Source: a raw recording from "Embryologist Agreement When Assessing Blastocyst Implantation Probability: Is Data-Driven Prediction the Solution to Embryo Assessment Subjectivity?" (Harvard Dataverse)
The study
143 time-lapse recordings, each of one human IVF embryo. The deposit's spreadsheets show that embryologists and a model graded the videos for implantation probability, and that three embryologists gave morphology (Gardner) scores. There are no treatment or control groups.

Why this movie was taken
It is one of the collection, not chosen for what it shows, so it may be uneventful. Its grades and outcome are not given. One living embryo lies in a round microwell of a time-lapse incubator (EmbryoScope-type, inferred). Grey is label-free transmitted light at one focal plane, with no fluorescent marker; the large ring is the well wall. Single panel, 474 frames about 15 min apart, 0.7 to 118.9 h on the instrument clock (frame 100 = 25.4 h, 200 = 50.4 h, 300 = 75.5 h, 400 = 100.5 h). Clock zero is inferred to be insemination. No treatment is recorded; insemination method, culture conditions and pixel size are unknown. Frames were resampled to even steps, so a few repeat; a later part without the embryo was cut. Compressed, shrunk to 360 px, labels blanked, not registered; abrupt whole-field jumps in position, focus or brightness are probably instrumental or from handling.

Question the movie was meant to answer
How does this embryo's appearance change over the recording, and when, as material for grading its implantation probability?

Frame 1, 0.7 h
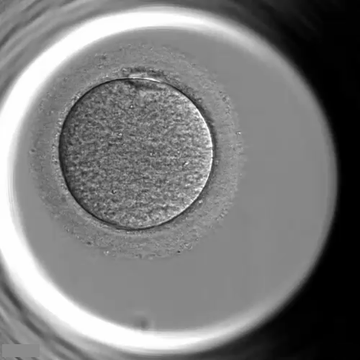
A fertilised, or just-inseminated, human egg is beginning about five days of development on stores its mother packed into it. The single large cell carries maternal mRNA, proteins and mitochondria that, from other work, run the first divisions until the embryo's own genome takes over around the four- to eight-cell stage. Around it lies the zona pellucida, a glycoprotein coat that binds sperm, blocks extra ones and later holds the blastomeres together. Normally sperm entry sets off calcium oscillations, the egg finishes meiosis II and releases a second polar body, two pronuclei form and meet, and cleavage, compaction and blastocyst formation follow. The recording tests whether this embryo makes those steps, and when, since timing and form are what graders use.

At 0.7 h the egg is one round cell with evenly granular cytoplasm and no visible pronuclei, as expected before they assemble. The zona forms a broad, finely textured coat, and the egg nearly fills it. The perivitelline space opens only at a small flattened gap at one pole, where a polar body probably sits, though none is clearly resolved. No cumulus cells remain, which suggests denuding for ICSI, but that is a guess. This frame alone cannot show whether the egg has been activated.

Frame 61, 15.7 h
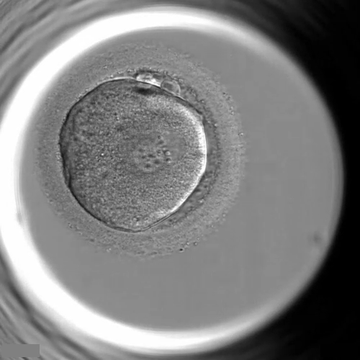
The egg has been activated and is now a zygote with two pronuclei, which form side by side and move inward together. By 9.7 h two smooth, rounded nuclear areas, each with dark nucleolar precursor bodies, lie next to each other near the cortex, on the side where the perivitelline space is widening. From about 13 h they overlap along the line of view and by 15.7 h look like one cluster of bodies closer to the cell centre. Two separate pronuclei point to normal fertilisation by one sperm, though the parental origin of each cannot be read here. In other work, a fertilisation cone and then dynein on microtubules bring mouse pronuclei inward [PMC7864974]; in human zygotes an aster from the sperm centrosome is thought to guide them, and DNA replication is under way by about this stage.

Beside the original polar gap, further material is present by 3.7 h and is a distinct rounded body by about 11.7 h. It is probably a polar body, possibly the second, though extrusion itself is not clear.

The cell also retracts slightly from the zona, and its smooth outline becomes ruffled opposite the widening space between 10.7 and 13.2 h, probably through actomyosin remodelling of the cortex.

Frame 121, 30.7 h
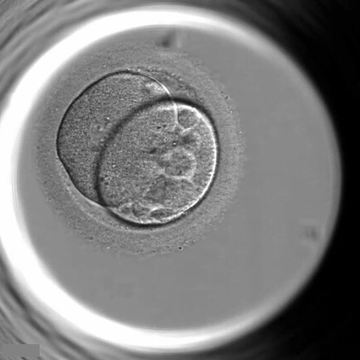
The zygote has completed its first mitosis and is now an embryo with two main cells. Two pronuclei are clear from 16.4 to 20.2 h, lying in contact with many of their precursor bodies gathered toward the interface between them. Both are faint at 20.4 h and gone together by 20.7 h, so their envelopes have broken down for spindle assembly. The ruffled cortex becomes smooth at the same time, consistent with mitotic rounding. Two or three dark granular bodies elsewhere in the cytoplasm outlast the pronuclei and are probably vacuoles or organelle clusters.

The cell is still undivided at 23.4 h, but by 23.7 h an actomyosin ring has presumably cut it into two similar blastomeres, with a polar-body-like sphere in the cleft. The cut itself looks clean until 24.2 h. At 24.4 h several rounded profiles appear over or in one blastomere, and its rim bulges into lobes from 24.9 to 26.2 h before settling by about 28 h. So the disturbance follows the division rather than forming the furrow. These are probably surface blebs and anucleate fragments; vacuoles or extra nuclei remain possible. They persist at 30.7 h, when a faint nucleus with nucleolus-like bodies shows that the other blastomere is in interphase.

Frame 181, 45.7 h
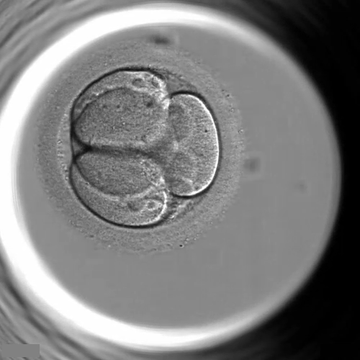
The embryo has gone through its second round of cleavage and most likely has four blastomeres. The nucleus seen at 30.7 h fades between 31.2 and 31.9 h, consistent with envelope breakdown. One blastomere has divided by 33.4 h, giving three cells, and between 33.9 and 34.4 h further outlines separate around a cell lying across the middle. By 35.7 h a deep cleft divides two cells, a curved outline crosses that cleft, and another blastomere sits beside them. A fourth cell lying over or under the pair explains this best, though one focal plane does not settle it. Sisters therefore divided within about an hour, close to synchrony.

No further division is visible through 45.7 h, consistent with a long interphase for DNA replication. The paired cells settle against each other along a flatter contact, probably through adhesion and cortical tension, while a gap opens between them and the zona. Dark spots in one at 43.2 h may be nucleolar bodies.

Rounded profiles persist over the side blastomere, which carries those present since the first division. Some remain visible while cells are dividing at 33.4 h, which favours fragments or vacuoles, but two larger ones could be nuclei. Small vesicle-like bodies also lie at the margins of the paired cells.

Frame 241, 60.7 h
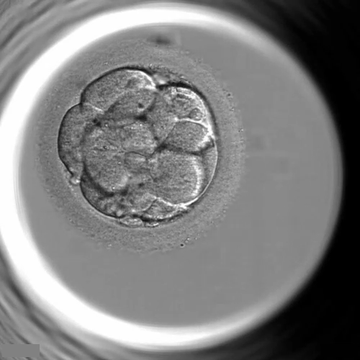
The embryo has gone through a fast third round of cleavage and then settled into a slower phase with roughly eight blastomeres. The side blastomere divides first: at 45.9 h its two large rounded profiles vanish, and by 46.2 h it is cut into smaller cells. The profiles may have been nuclei whose envelopes broke down, or may simply have been hidden as the cell rounded. The other blastomeres follow between 46.7 and about 48.7 h, leaving about eight overlapping cells. So near-synchronous a jump strengthens the case for four cells beforehand. Cleavage partitions existing cytoplasm without growth, so the cells shrink within an unchanged zona.

From 53.2 h, boundaries among the central cells blur, and at 60.7 h smaller profiles lie between them. Early E-cadherin-based adhesion is possible, but overlap or further divisions could look similar. The scalloped outline shows that compaction is not complete. In other work, major genome activation occurs around this stage; it cannot be seen here.

A rounded body persists in or over one peripheral blastomere, perhaps a vacuole, fragment or polar body. Small blebs and granular material at the margin by 58.2 to 60.7 h suggest modest fragmentation.

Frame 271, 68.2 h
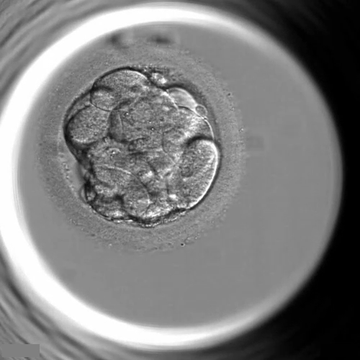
The embryo has left its slow phase and begun a fourth round of cleavage, moving beyond eight cells. Little changes until 62.2 h. Then at 62.7 h a new boundary cuts across a rounded blastomere at the rim, and by 62.9 to 63.2 h another region has split into smaller lens-shaped profiles while a third cell bulges outward. Arrangement and outlines keep shifting through 68.2 h, when more and smaller cells are present. Several large cells remain, so the round looks staggered and perhaps incomplete. Overlap prevents a count, and some of the change may be cells sliding over one another.

Cell borders blur at 64.4 h, but distinct rounded blastomeres are back by about 65 to 67 h. This argues against sustained compaction: mitotic rounding probably loosens contacts that E-cadherin and cortical tension would otherwise flatten. The outline is still scalloped at 68.2 h, although the mass has drawn away from the zona on one side.

Small blebs and granular clusters now sit at several margins, so fragmentation appears to be increasing. The persistent rounded body lies at the outer edge beside a clear, membrane-bound profile, which favours a fragment or polar body over a vacuole.

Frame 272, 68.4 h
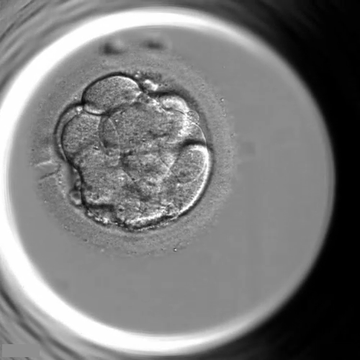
The embryo's zona has probably been breached from outside, most likely by laser-assisted hatching on day 3. Two short, roughly parallel lines now cross most of the coat's thickness beside the gap where the cell mass had drawn back; they were absent at 68.2 h. They appear within one sampling step, along with a jump in well position and focus that suggests handling. Embryo-driven hatching is very unlikely: it normally needs an expanding blastocyst that stretches and thins the zona, and this one is still thick. In other work, clinics open a 25 to 30 micrometre hole in the day 3 zona by laser so that trophectoderm will herniate for later biopsy [PMC5760060]. Infrared pulses melt the glycoprotein matrix locally, and operators aim at a wide perivitelline space to spare the cells. The purpose here could be easier hatching or access for biopsy, but no procedure is recorded.

The blastomeres beside the opening show no obvious lysis. Several cells look rounder and more sharply bounded, perhaps through looser contacts after handling, but the focus change could explain this, so no new division can be claimed.

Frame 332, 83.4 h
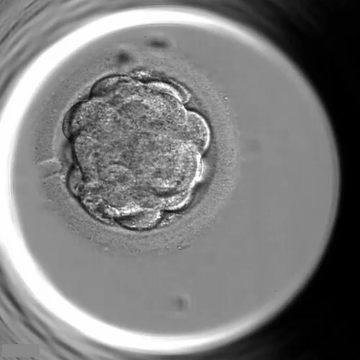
The embryo is becoming a many-celled morula and starting to compact, after an earlier attempt that did not hold. From 70.9 to 73.4 h the blastomeres flatten together, and central borders fade into a broad smooth mass while a few cells bulge outside it. E-cadherin adhesion and actomyosin tension at the free surfaces would produce this. By 75.4 to 75.9 h large rounded profiles stand apart again, the biggest about half the original egg's width. That is the size of an undivided eight-cell blastomere, although a compacted group could look the same. From 76.4 to 77.9 h the large profiles give way to cells about a third of the egg's width, around a deep cleft by 78.4 h. A burst of division, with mitotic rounding loosening contacts, is the likely reason: late cells finishing the fourth round, others probably entering a fifth.

From 80.9 to 83.4 h the cleft is gone and inner borders blur once more, but the rim remains scalloped, so compaction is incomplete. Marginal granular fragments lie outside the mass. No cavity is visible. One rounded cell presses against the inner mouth of the zona opening at 81.9 to 82.4 h and then draws back without passing through; the sides of the opening look unchanged.

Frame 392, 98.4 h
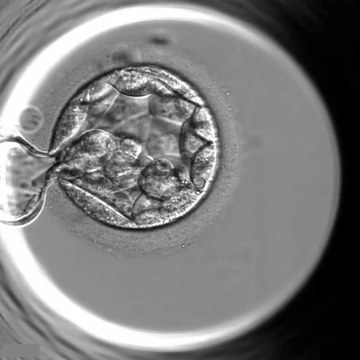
The embryo has become a blastocyst and is already hatching through the opening made on day 3. Compaction finally holds from 85.4 to 88.4 h, when cell borders fade and the outline smooths; a few small bodies stay outside the mass. By 89.2 h clear spaces open between the cells, and by 93.4 h they form a cavity lined by outer cells. In other work, trophectoderm sealed by tight junctions pumps in sodium, and water follows.

The embryo fills the zona by 93.4 to 94.2 h, and at 94.2 h a small rounded body already pokes into the opening. It stays there for two hours until a second cell follows at 96.2 to 96.7 h. Then herniation is fast: a lobe of cells is out by 96.9 h, and by 97.4 h it is a large, thin-walled, fluid-filled sac joined by a narrow neck. Fluid pressure is probably pushing trophectoderm through the weak point while the zona is still thick. In other work, zonas opened on day 3 likewise do not thin, and trophectoderm herniates as soon as the cavity expands [PMC5760060]. A free body appears beside the sac at 97.2 h, away from the leading body, so its source is uncertain.

Rounded cells cluster inside, reaching the neck. They may include the inner cell mass, but they look loose, and some could be excluded cells or fragments.

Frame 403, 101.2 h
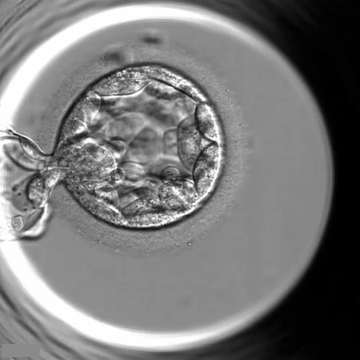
The blastocyst is feeding cells through the zona opening, and its inner cluster is tightening into what is probably the inner cell mass. From 98.4 to 100.2 h the loose cells inside the neck draw into one compact, smoother-edged mass, probably through cadherin adhesion and cortical tension. This strengthens the inner cell mass reading, although focus shifts could contribute and a few round bodies remain apart as possible excluded cells or fragments.

A cell or lobe enters the neck by 98.9 to 99.4 h and bulges into the sac by 100.2 h; more cell profiles line the sac by 101.2 h. The sac's taut outline turns angular and folded at the end, suggesting local slackening or actomyosin contraction. The blastocyst does not collapse as a whole, since trophectoderm still presses on the thick zona and polygonal cells surround an open cavity. The probable inner cell mass lies against the narrow neck; in other work, constriction there can trap or split it, but no split is seen.

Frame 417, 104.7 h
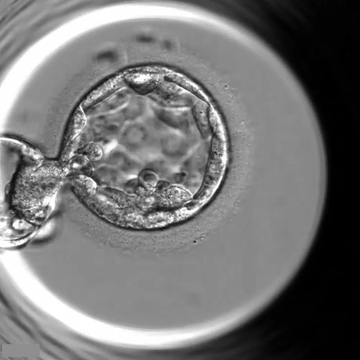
The blastocyst has squeezed its probable inner cell mass out through the zona opening. At 101.7 h the compact granular mass straddles the neck in an hourglass shape; by 102.4 h most of it lies in the sac outside, where it stays through 104.7 h. The sac wall is crumpled during the passage, so the mass moves from the filled zona compartment into a slack one. Transit in about an hour suggests that this pressure difference, perhaps with trophectoderm contraction, drove a deformable, cohesive cluster through the gap, rather than cells crawling one by one. The mass was not trapped in the opening, although the few rounded cells left just inside the neck could be remnants of it or excluded cells.

The cells remaining inside the zona then flatten: their scalloped inner faces become straighter and thinner by 104.2 h, around a clearer cavity. Trophectoderm stretching under fluid pressure is likely. A granular cluster with a rounded body still lines the zona wall away from the neck. It may be thicker trophectoderm or excluded cells, but some inner cell mass there cannot be ruled out, so identity remains provisional without lineage markers.

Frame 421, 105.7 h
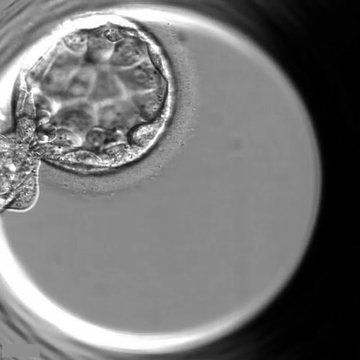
The half-hatched blastocyst shifts and probably rolls within its well as one connected unit, while the cells still inside the zona keep their cavity open. It drifts slightly by 105.2 h, swings toward the wall within one interval by 105.4 h, then stays put. The well hardly moves in the picture during the swing, so the embryo moved relative to it. A shape change in the outer sac pressing on the wall could have levered or pulled the zona along, but the sac is now mostly out of view and a jolt from handling cannot be excluded.

The new orientation shows trophectoderm face-on, as a mosaic of polygonal cells with clear borders, some with rounded nucleus-like profiles. This cohesive sheet fits a junction-sealed epithelium. The granular cluster lining the zona now appears as separate domed cells in a thinner layer, but rolling has changed the optical section, so this view cannot decide between trophectoderm and inner cell mass left inside.

Granular tissue still bridges the opening, and a smooth lobe bulges beside the neck outside, probably a trophectoderm cell. Hatching remains incomplete.

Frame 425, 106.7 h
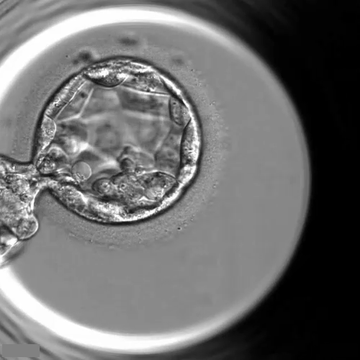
The half-hatched blastocyst turns again, and the cells still inside the zona stretch into a flatter, tauter trophectoderm. The embryo leaves the well wall within one interval, by 105.9 h, then holds its position. A change in sac shape could have pushed it off, but handling is equally possible. Long, straight cell borders face an open cavity through 106.7 h, so the epithelial seal and fluid pressure are probably maintained, although the turn exposes a different part of the sheet.

The new view brings back a thick, granular, multilayered cluster lining one side of the zona. Its thickness fits inner cell mass left inside, or excluded cells, better than a single layer of trophectoderm, but without markers its identity stays open. Small rounded bodies on its surface keep rearranging, and a smooth sphere lies nearer the neck by 106.7 h; these are probably loosely held cells or fragments.

Fine strands converge through the neck, suggesting cells stretched between compartments. Outside, a rounded lobe bulges by 106.7 h, but no further transit is clear.

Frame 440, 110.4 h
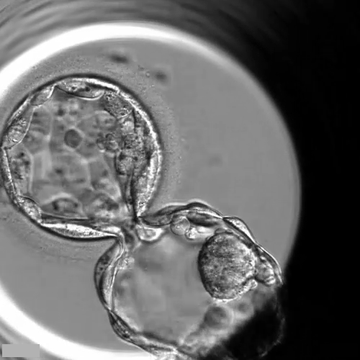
The blastocyst is refilling its outer sac, and its probable inner cell mass rounds up into a compact ball. The embryo turns from 107.2 h and swings the sac into view by 107.9 h, when its wall is folded closely around the granular mass. By 110.4 h trophectoderm stretches around a wide, clear cavity, so it has probably resealed or stayed sealed, with ion pumping drawing water in; fluid from the zona compartment could also contribute, although that cavity stays open.

The mass lies near one wall at 108.7 h, tethered by strands to the other side. It then moves away, leaving a fine thread on the first wall at 109.2 to 109.7 h, and is a smooth ball against the far wall by 109.9 to 110.4 h. Expansion probably peels weak contacts while cadherin adhesion and cortical tension round the cluster, though rolling may exaggerate this.

Its cohesion strengthens the inner cell mass reading. A few loose spheres lie elsewhere in the sac, one near the neck until 109.7 h and another near the wall at 110.2 to 110.4 h, so not every cell outside the zona is held in the ball or the epithelium. The looser cluster inside the zona stretches toward the neck, and its identity remains open.

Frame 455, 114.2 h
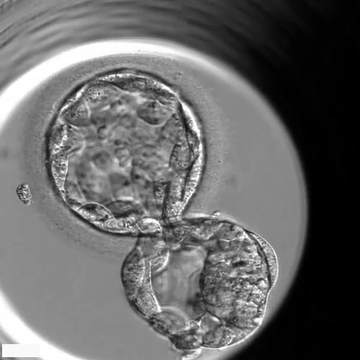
The outer sac of the half-hatched blastocyst collapses abruptly and then begins to refill, while the compartment inside the zona stays open. The sac is still widely expanded at 113.2 h, but by 113.4 h, one sampling step later, it is a crowded mass about a third narrower with almost no cavity. Its trophectoderm changes from a stretched sheet to thick, bulging cells, as expected when the same cells cover less area. A sudden leak through tight junctions, with actomyosin contraction, is likely. Spontaneous collapse is well known in human blastocysts; its mechanism is unsettled, and it goes with lower pregnancy rates in pooled studies [PMC10546075].

A small cavity has reopened by 113.7 h and widens through 114.2 h, suggesting that junctions resealed and ion-driven water entry resumed. The zona compartment does not collapse with the sac, so tissue in the neck probably limits fluid exchange.

Before the collapse, bright inclusions had already appeared in the smooth probable inner cell mass from 110.9 h; they may be fluid spaces or dying cells. Afterwards a broad granular region occupies its side of the sac, probably the mass overlain by folded trophectoderm. The embryo also shifts off the well wall, so rotation may contribute. A small cell cluster protrudes from the sac.

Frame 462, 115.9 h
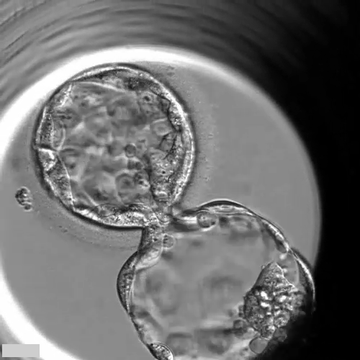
The outer sac re-expands, confirming that the collapsed trophectoderm could reseal and inflate again. Its cavity widens modestly to 114.7 h, then markedly by 115.2 to 115.4 h, and keeps growing through 115.9 h as bulging wall cells flatten into a thin sheet. Ion pumping with water following is likely, although fluid from the still-open zona compartment could contribute.

As the wall unfolds, the granular probable inner cell mass emerges as a separate body by 114.7 h, supporting the idea that crowded trophectoderm had hidden it. Expansion then seems to pull on it: it is drawn to a point at the wall from 115.2 h, and by 115.9 h that tip has come free, leaving a small remnant on the wall.

The mass does not regain its smooth outline. Bright profiles, already present before the collapse, are larger and more numerous from 114.9 h, and small bodies line its surface. Cells may be loosening, with fluid-filled spaces, vacuoles or dying cells possible; the earlier inclusions mean the collapse cannot be the whole cause, and rotation or focus could exaggerate the change.

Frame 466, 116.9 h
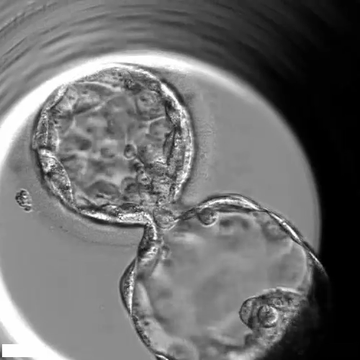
The outer sac keeps expanding, and its probable inner cell mass draws in or turns, so that a different, smaller face is shown. The sac's far wall moves outward by 116.7 h and its trophectoderm thins; about as much clear cavity is in view by 116.9 h as before the collapse. Continued ion pumping and water entry is the simplest cause, and the zona compartment stays open, so fluid need not have come from there.

The freed tip of the mass blunts by 116.2 h. Between 116.4 and 116.7 h the bright profiles inside it disappear, and by 116.9 h a lower mound sits against the wall, with a sharply outlined rounded body within it and a lobe at its edge. Cortical tension and adhesion may pull the released edge in, but so quick a change is more likely to include rolling or a new focal section of the mass. It therefore does not show that the cells have regained cohesion. The rounded body may be a rounded or dying cell, or a vacuole.

Inside the zona, the granular tissue and a chain of small rounded bodies still converge on the neck, where a rounded cell lies by 116.9 h. Its direction of travel is unclear, so no transit can be claimed.

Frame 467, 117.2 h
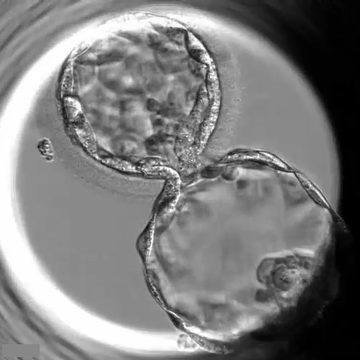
The half-hatched blastocyst keeps both compartments inflated and shows no clear new developmental step. The embryo, the well and the free fragment jump together within one interval, so this is probably handling or stage movement plus refocusing, not rolling by the embryo. The trophectoderm of the outer sac remains thin and taut around a wide cavity. Its probable inner cell mass may sit slightly farther from the neck, which would fit continued slow filling, but a small tilt could do the same.

The new focal plane shows several rounded lobes around that mass, so its surface is knobbly rather than smooth. The sharply outlined body within it now contains granular material, favouring a rounded or dying cell over a simple vacuole.

Granular tissue still joins the compartments, and dark, rounded cells line the sac just beyond the neck. The cell seen in the neck at 116.9 h is no longer distinct; focus prevents any claim that it passed through. A small cell cluster outside the sac's far end is probably the protrusion seen at 114.2 h.

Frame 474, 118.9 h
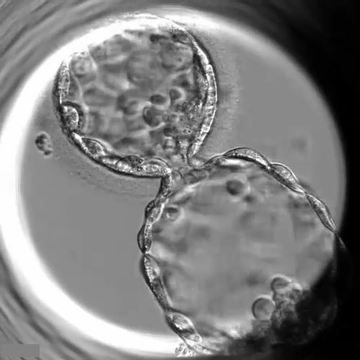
The probable inner cell mass carries loosely held rounded cells and may be shedding them into the outer cavity. A smooth sphere bulges from its surface by 117.7 h. By 117.9 h that sphere is gone from the surface and a similar, out-of-focus body lies apart in the cavity. It may be the same one detached, although the release is not seen and loose spheres were already present in the sac by 110.4 h. It persists to 118.4 h and fades by 118.7 h, perhaps as it moves out of focus, while two other round bodies project from the mass through 118.9 h. Weakened adhesion, dying cells or exclusion of abnormal cells could explain this; mitotic rounding alone would not explain a free body.

The trophectoderm keeps both cavities inflated, and the sac is still widening. Its wall now shows spindle-shaped cell bodies linked by thin stretches, consistent with a taut epithelium, though focus contributes. Loose round bodies also gather inside the zona near the neck, without clear transit. The recording ends with a large blastocyst still only half hatched, and its inner cell mass less cohesive than at 110.4 h.

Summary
A human zygote used maternally stored components to cleave, then built an epithelium that pumped fluid and drove it through its coat. Two pronuclei were visible by 9.7 h and broke down together by 20.7 h. The cell divided cleanly between 23.4 and 23.7 h, then blebbed from 24.4 h. It reached probably four cells by 35.7 h and about eight by 48.7 h, and a fourth round began at 62.7 h. An early flattening at 73.4 h reversed, probably as cells divided. Compaction held from 85.4 to 88.4 h, presumably through cadherin adhesion and cortical tension.

The zona was probably opened by laser at 68.4 h. Spaces opened from 89.2 h and formed a cavity by 93.4 h. A small body entered the opening at 94.2 h, and by 97.4 h a trophectoderm sac bulged through while the zona was still thick. The probable inner cell mass squeezed out between 101.7 and 102.4 h and was a compact ball by 110.4 h. The outer sac collapsed between 113.2 and 113.4 h, was refilling by 113.7 h and was widely open by 115.9 h. Rounded cells stood out from the mass from 117.7 h. Hatching remained incomplete at 118.9 h.

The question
The movie answers the descriptive question clearly for the main stages and partly for details. One cell (0.7 h) becomes a scalloped, multicellular embryo with marginal fragments (68.2 h), a blastocyst already herniating (101.2 h), a half-hatched one refilling after outer-sac collapse (114.2 h), and a large one with taut trophectoderm (118.9 h). In favour of a good grade are two pronuclei, prompt and nearly synchronous early cleavage, and blastulation by 93.4 h. Compaction is not late: in one series, embryos that became blastocysts reached two cells at 25.0 h and a compacted morula at 90.4 h on average [PMC6955590], if this clock also starts at insemination. Against a good grade are blebbing after the first division, fragmentation, the reversed early compaction, the collapse, which goes with lower euploidy and pregnancy rates in pooled studies [PMC10546075], and loosening of the inner cell mass. The early hatching reflects the opened zona and should not be read as vigour. Exact counts beyond four cells and inner cell mass quality stay uncertain in one focal plane. Implantation itself cannot be judged: the movie shows neither chromosomes nor outcome.

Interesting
First, the outer sac collapsed within one 15-minute step while the zona compartment stayed inflated. Tissue in the neck may act as a valve, making two partly independent cavities. I am confident of the difference, less of the cause. A fluorescent dextran injected into one cavity, with junction staining, would test exchange.

Second, the probable inner cell mass left through a narrow opening in about an hour, into a slack sac, but granular tissue remained inside the zona. That tissue could be inner cell mass left behind or excluded cells. Splitting is the usual worry, though trapped inner cell masses after day 3 opening did not raise identical twinning in one large series [PMC5760060]. Transit is fairly certain; identity is not. NANOG, GATA6 and GATA3 staining, and comparison with unbreached embryos, would help.

Third, the mass was a smooth ball at 110.4 h but held bright inclusions from 110.9 h, before the collapse, and bore or released rounded cells by 117.9 h. So the collapse cannot be the only cause. Cell death, removal of abnormal cells or mechanical peeling are possible; confidence is low because focus changed and loose spheres were already in the sac. Z-stacks with a death marker, and sequencing of loose cells against the mass, could separate these.

